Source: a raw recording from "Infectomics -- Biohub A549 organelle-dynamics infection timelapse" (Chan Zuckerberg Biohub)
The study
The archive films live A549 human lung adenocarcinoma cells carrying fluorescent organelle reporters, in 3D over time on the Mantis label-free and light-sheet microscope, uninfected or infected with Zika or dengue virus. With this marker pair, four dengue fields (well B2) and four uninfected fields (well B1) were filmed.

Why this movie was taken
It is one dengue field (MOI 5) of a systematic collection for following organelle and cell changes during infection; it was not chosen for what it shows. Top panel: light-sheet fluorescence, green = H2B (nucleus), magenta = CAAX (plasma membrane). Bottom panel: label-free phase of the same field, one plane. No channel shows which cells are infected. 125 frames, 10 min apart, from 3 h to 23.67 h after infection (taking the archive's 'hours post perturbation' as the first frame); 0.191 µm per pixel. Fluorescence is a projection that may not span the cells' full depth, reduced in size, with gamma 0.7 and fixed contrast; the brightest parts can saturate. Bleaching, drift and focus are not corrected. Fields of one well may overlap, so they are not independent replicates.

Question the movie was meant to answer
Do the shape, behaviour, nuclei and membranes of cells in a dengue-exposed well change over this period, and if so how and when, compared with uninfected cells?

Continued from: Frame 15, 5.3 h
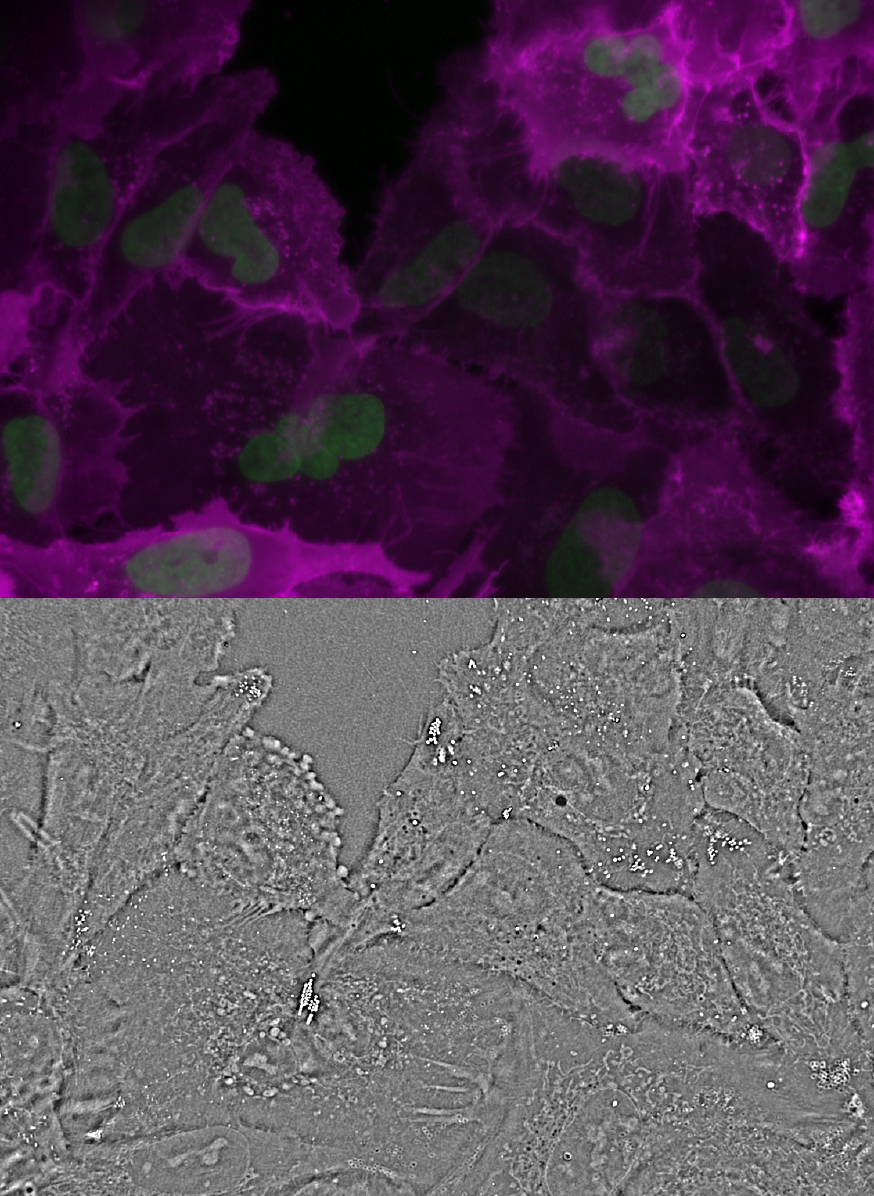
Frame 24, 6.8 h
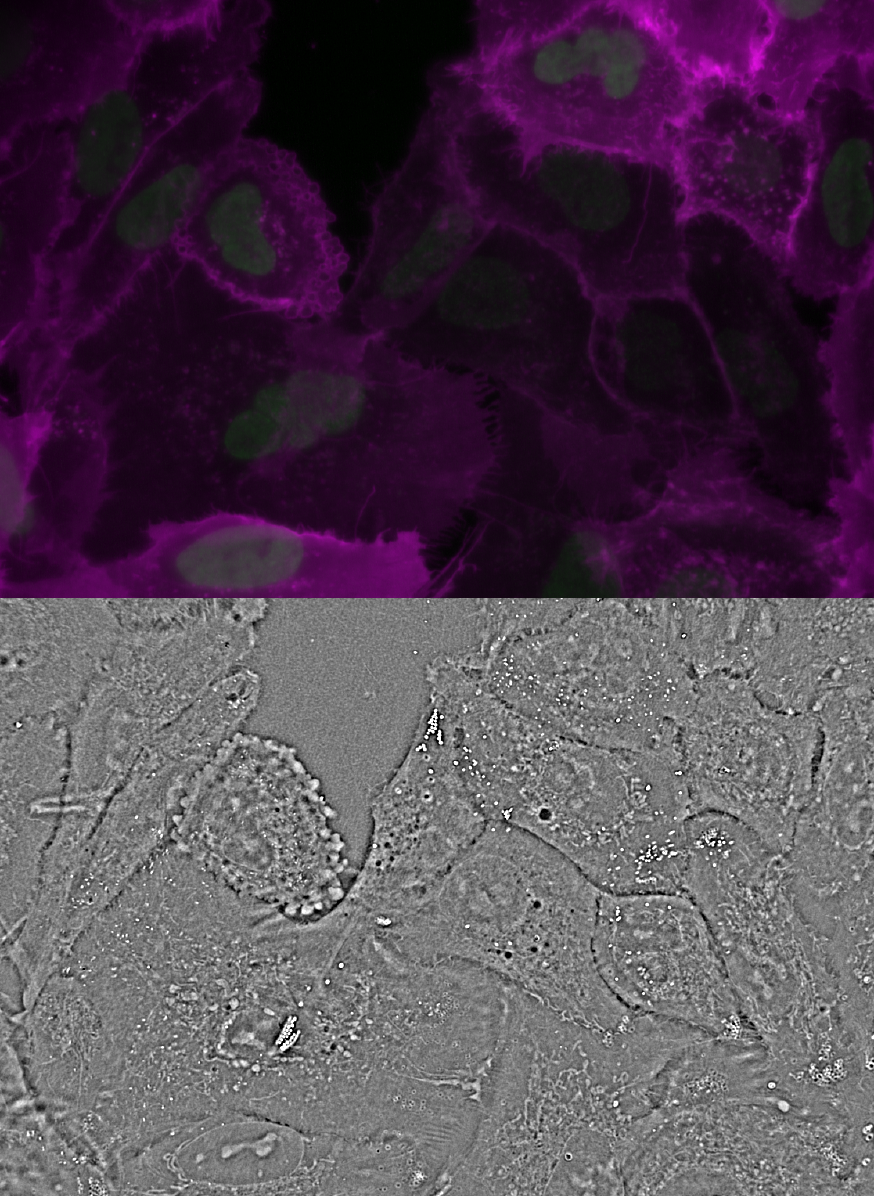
The triangular cell has stopped bridging and is contracting into a compact oval. Its foot blunted and withdrew, and the CAAX-outlined, phase-bead-like bumps, confined to the gap-facing edge at 5.3 h, now ring most of its margin. Weakening adhesion and cortical actomyosin tension would produce this, probably as blebs or small ruffles. Its nucleus has shortened but H2B shows neither mitotic condensation nor fragmentation, so division or apoptosis cannot be inferred. One rounding cell is not evidence of dengue.

The CAAX patch over the multinucleate cell has spread stepwise from the middle lobes across the right-hand ones, with a defined edge and a link to the membrane strand above. That favours a neighbour's lamella sliding over it rather than clustered vesicles.

The strongly labelled bottom cell kept migrating: its front exchanged filopodia for a broad, blunt edge while its nucleus followed. The former climbing cell's nuclei shifted toward the gap, and its remaining strands shortened, again suggesting withdrawal. All visible chromatin remains interphase.

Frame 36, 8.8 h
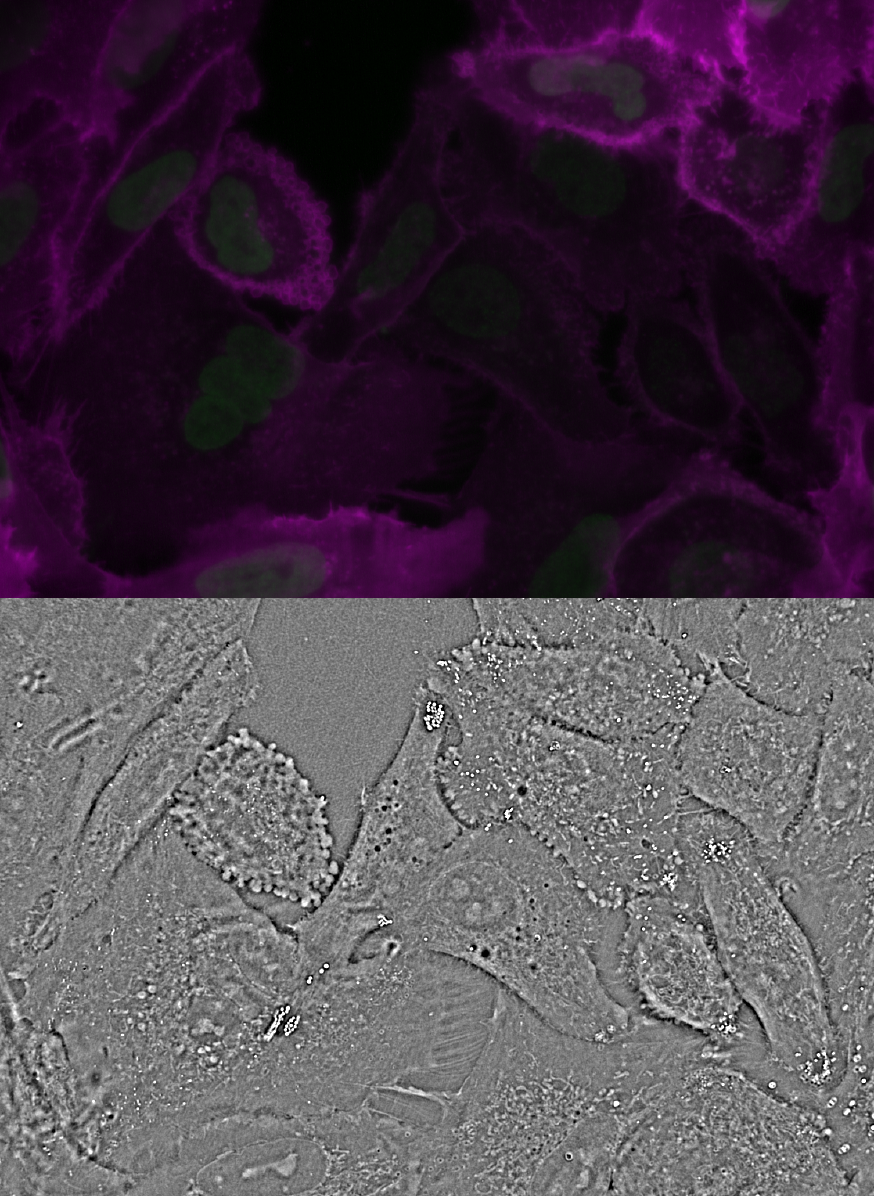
Contraction now spreads beyond one cell on the gap side of the sheet. The former triangular cell stays oval, and its phase-bright bumps, mostly marginal at 6.8 h, now cover its upper surface; its nucleus stays whole, so sustained blebbing or ruffling without apoptosis is likeliest. To the right, a small CAAX-outlined cell shrank and became beaded, opening a space beside it from about 7.8 h, while its right-hand neighbour narrowed into a spindle. The former climbing cell also drew its margins into a dense-rimmed lens, stretching its lobed nuclei sideways. Raised actomyosin tension with weakening adhesion would explain all of these. Uninfected fields filmed the same way also hold contracting cells with beaded margins, one from as early as 5.8 h, so dengue is not needed to explain this. H2B and CAAX have faded to at most about 6% and 18% of their starting signal, as in uninfected cells, which makes light stress a plausible shared cause.

The multinucleate cell's nuclear cluster turned and slid out from under the CAAX patch, whose edge barely moved, so the patch is a separate sheet of membrane, a neighbour's or a lamella of the same cell. The bottom cell kept advancing. All visible chromatin remains interphase.

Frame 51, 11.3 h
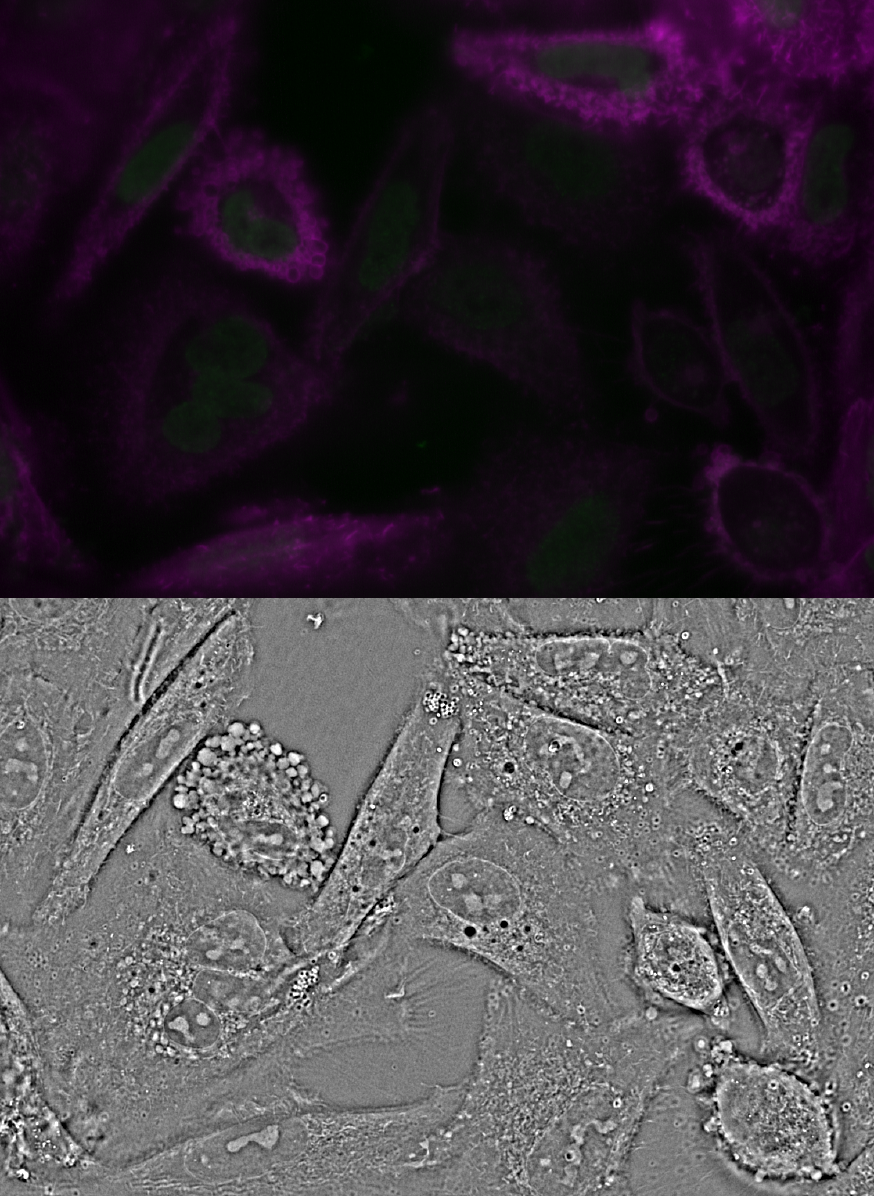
Contraction has become a wider retreat, and the cells are giving up ground they had gained. The broad cell at lower right began drawing in by 9.3 h, trailed fibres at 10.0 h and was a compact oval by 10.5 h, later growing a cluster of blebs on one side. Actomyosin contraction overtaking adhesion probably explains this; its H2B is too faint to exclude mitotic rounding. The bottom cell reversed: its blunt front peaked near 9.3 h, then withdrew and became ragged, opening substrate beside it. The lamella next to the multinucleate cell shrank toward the clustered nuclei, so the patch I assigned to a neighbour may have been that cell's own lamella.

The former triangular cell's bumps swelled into hollow CAAX rings, clearly favouring blebs over ruffles, while its indented nucleus stays unfragmented. Neighbouring nuclei keep distinct nucleoli, their greater clarity perhaps a focus change. Cells in uninfected fields contract, bleb and open bare substrate over the same hours, so a shared stress, probably light, explains the retreat better than dengue does.

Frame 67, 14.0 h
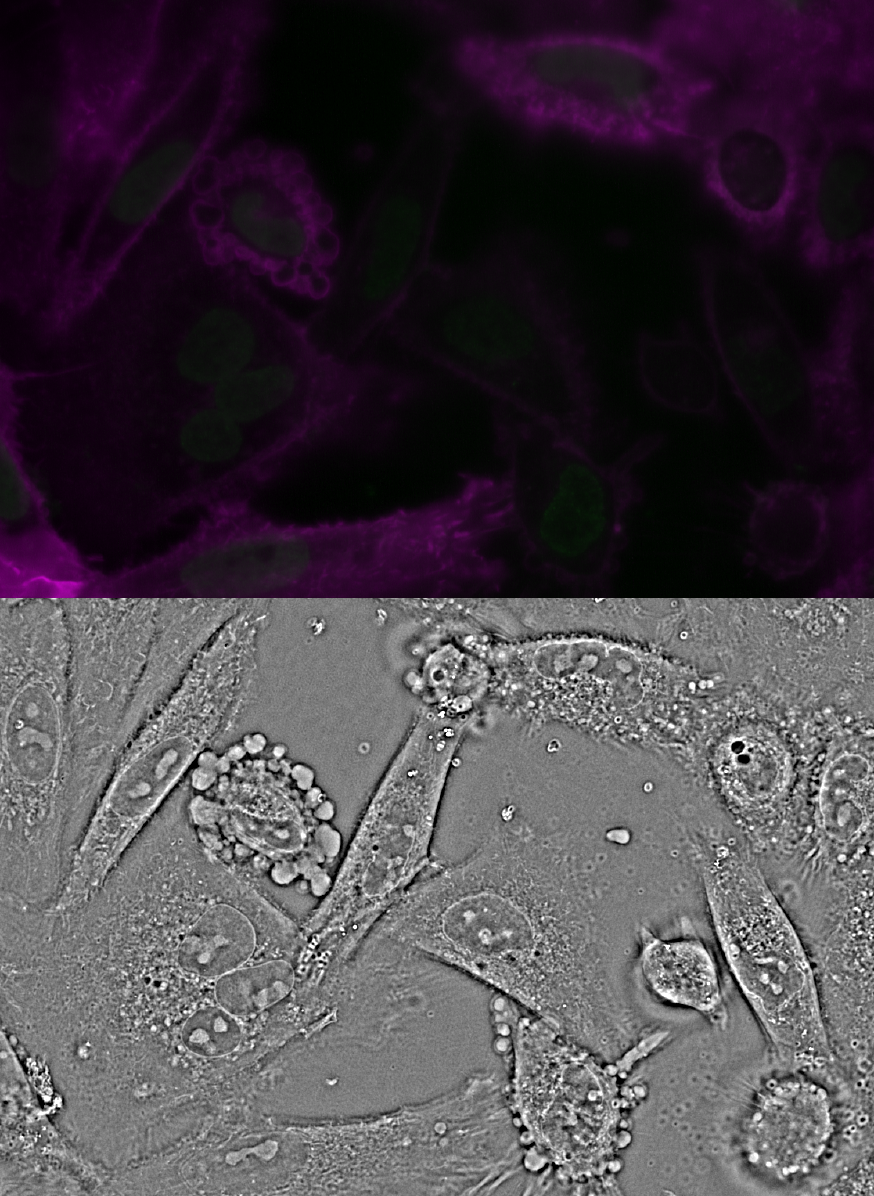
Individual cells are now collapsing, at different times, while others stay spread. Below the lens-shaped cell, a flat neighbour narrowed to a triangle by 12.2 h, became a teardrop trailing retraction fibres by 12.7 h, and within the next ten minutes snapped into a small ball with large blebs, exposing the substrate it had covered. Such rapid contraction and blebbing suggests apoptosis, through ROCK-driven actomyosin, but no fragmented H2B is resolved. The flat cell at the lower middle followed at 13.5 to 14.0 h; its nucleus looks smaller and brighter, perhaps compacted or just thicker after rounding.

The lower-right cell shrank and rounded without dividing since 10.5 h, arguing against the mitotic rounding I left open. The former triangular cell's blebs became fewer and larger, perhaps because weakened cortical actin no longer retracts them, yet its nucleus is whole.

The multinucleate cell stays spread, and the bottom cell has pushed a spiky front out again. Uninfected fields also contain blebbing, contracted cells beside spread ones by now, so this patchiness probably reflects individual stress tolerance more than uneven infection.

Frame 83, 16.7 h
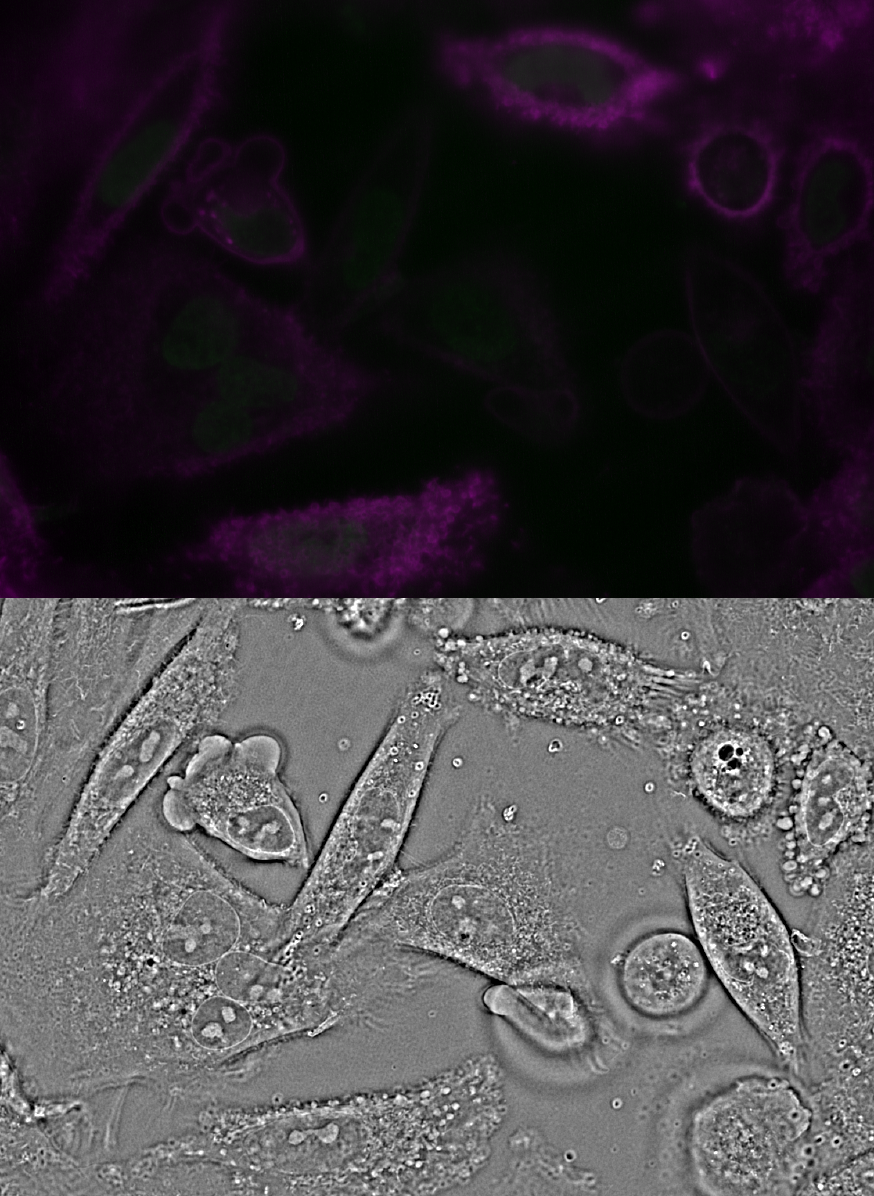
Several contracted cells are now diverging, some dying and others surviving damage. The flat lower-middle cell that began collapsing at 13.5 h finished within about an hour: its small blebs gave way to a few large ones by 14.8 h, H2B shrank to a compact spot by 15.3 h, and only smooth, balloon-like lobes remain, with no clear chromatin. That sequence suggests death, probably apoptosis progressing to swelling and membrane failure, though tilt or dimming could hide the nucleus. The teardrop-derived ball ballooned too, then came off its neighbour by 15.8 h.

The former triangular cell keeps an intact nucleus with nucleoli after nine hours of contraction, and its blebs have gathered at one pole while the other edge smoothed. Weak cortex at that pole would channel internal pressure there, as in other polarised blebbing cells.

The small angular cell became a smooth sphere, and the lower-right one broadened into a granular disc; swelling is likely, although respreading could explain the second. The bottom cell has shortened its rear, and the far-right cell now blebs. The multinucleate cell stays spread. Blebbed and rounded cells are also common in uninfected fields at this time, so their presence alone does not indicate dengue.

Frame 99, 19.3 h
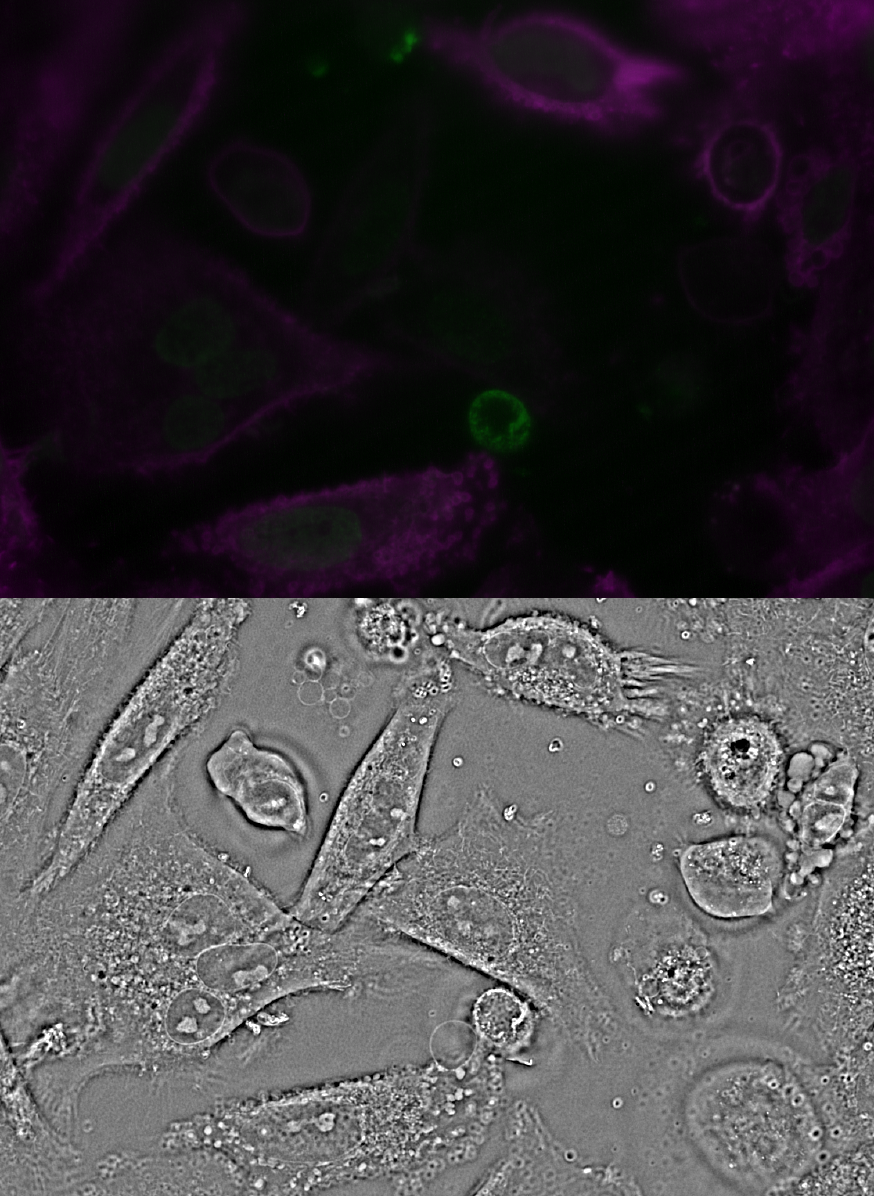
Several damaged cells are now passing from contraction to lysis. The small angular cell, a smooth sphere at 16.7 h, lost its outline between 17.8 and 18.2 h, leaving a granular remnant. At the upper gap, what is probably the loosened teardrop-derived ball ballooned again at 17.2 h and left a granular remnant with vesicle-like ghosts. These endings point to membrane rupture, probably secondary necrosis after apoptosis, or primary lytic death.

The lower-middle corpse condensed into a small ball whose H2B-channel signal jumped about eightfold between 17.8 and 18.0 h, to several times what its whole nucleus showed at 14 to 15 h. Bleached chromatin merely turning into view should not exceed that, so dead-cell autofluorescence is likelier. Weaker signal in the other two remnants fits, though chromatin that lay outside the imaged depth cannot be excluded.

Collapse is still spreading: the right-hand spindle cell thinned its rear into a tail, withdrew it and rounded up by 18.8 h, while its neighbour's blebs enlarged. The former triangular cell's polar bleb grew and withdrew repeatedly, so its cortex still contracts, correcting my suggestion at 14.0 h. The multinucleate cell stays spread. Contraction and blebbing are shared with uninfected fields, but by now sudden collapses that bare substrate within ten minutes have occurred in all three dengue fields examined and in none of three uninfected ones. With one well each, this only hints at dengue.

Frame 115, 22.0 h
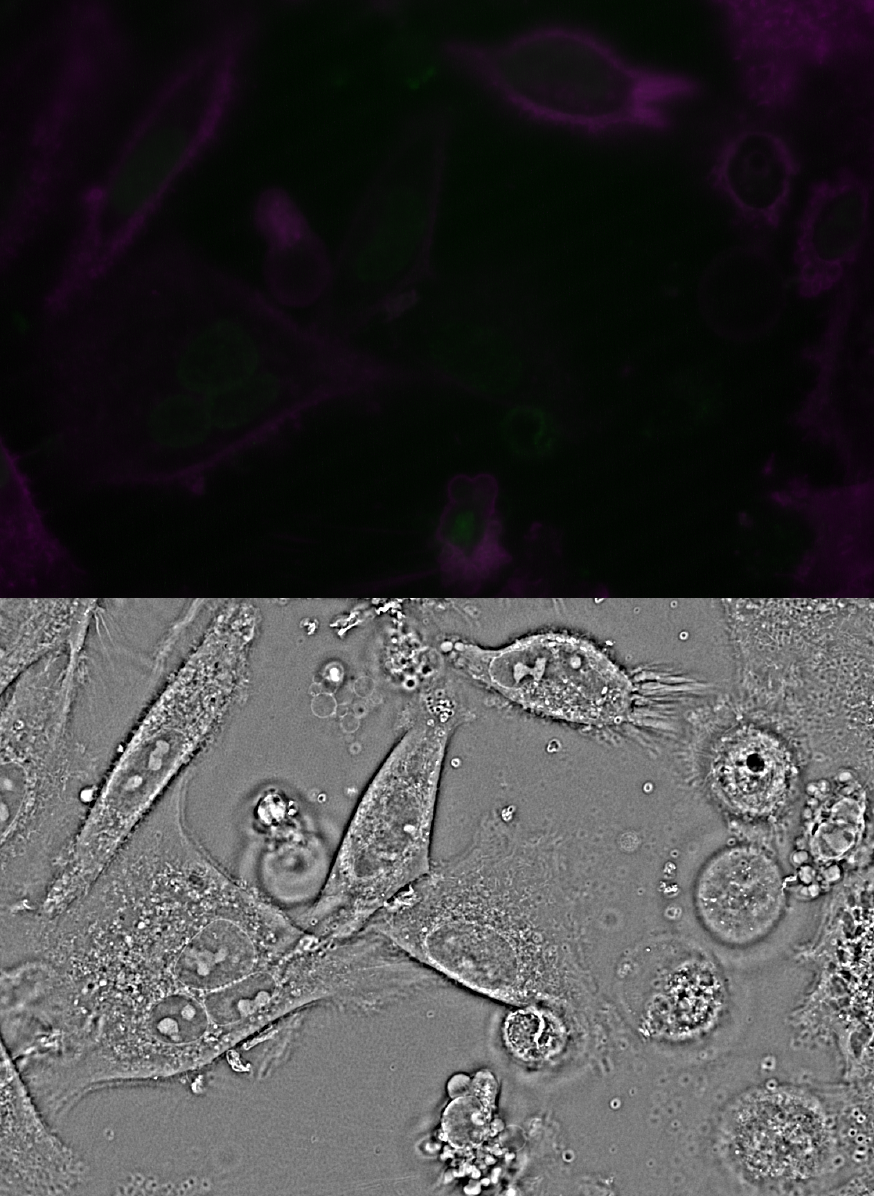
Two more cells have collapsed, so death keeps spreading asynchronously. The compact oval cell, which I take to be the former triangular cell, shifted its large bleb from one side to the other by 20.2 h and tightened to a near-sphere by 21.2 h. It then ballooned into several lobes at 21.5 h and by 22.0 h was a dense granular clump beside a pale, CAAX-rimmed balloon. Its cortex probably contracted hard, then failed; this terminal swelling suggests secondary necrosis or primary lysis.

The bottom cell was still fully spread at 21.8 h, with its nucleus and nucleoli intact, then shrank within a single ten-minute interval to a blebbing heap at its former front. Its H2B is now compact and about three times brighter, fitting apoptotic condensation, although rounding also thickens a nucleus. So fast a loss of adhesion points to a switch-like trigger rather than the slow contraction of its neighbours.

The older corpse's H2B-channel rim faded steadily, through bleaching, leakage or rotation. The multinucleate and elongated cells remain spread, with nucleoli intact. Uninfected fields filmed alike also lose cells, but mostly by slow rounding; abrupt collapses are more frequent in dengue fields, so infection may contribute to this late mode of death, with only one well per condition.

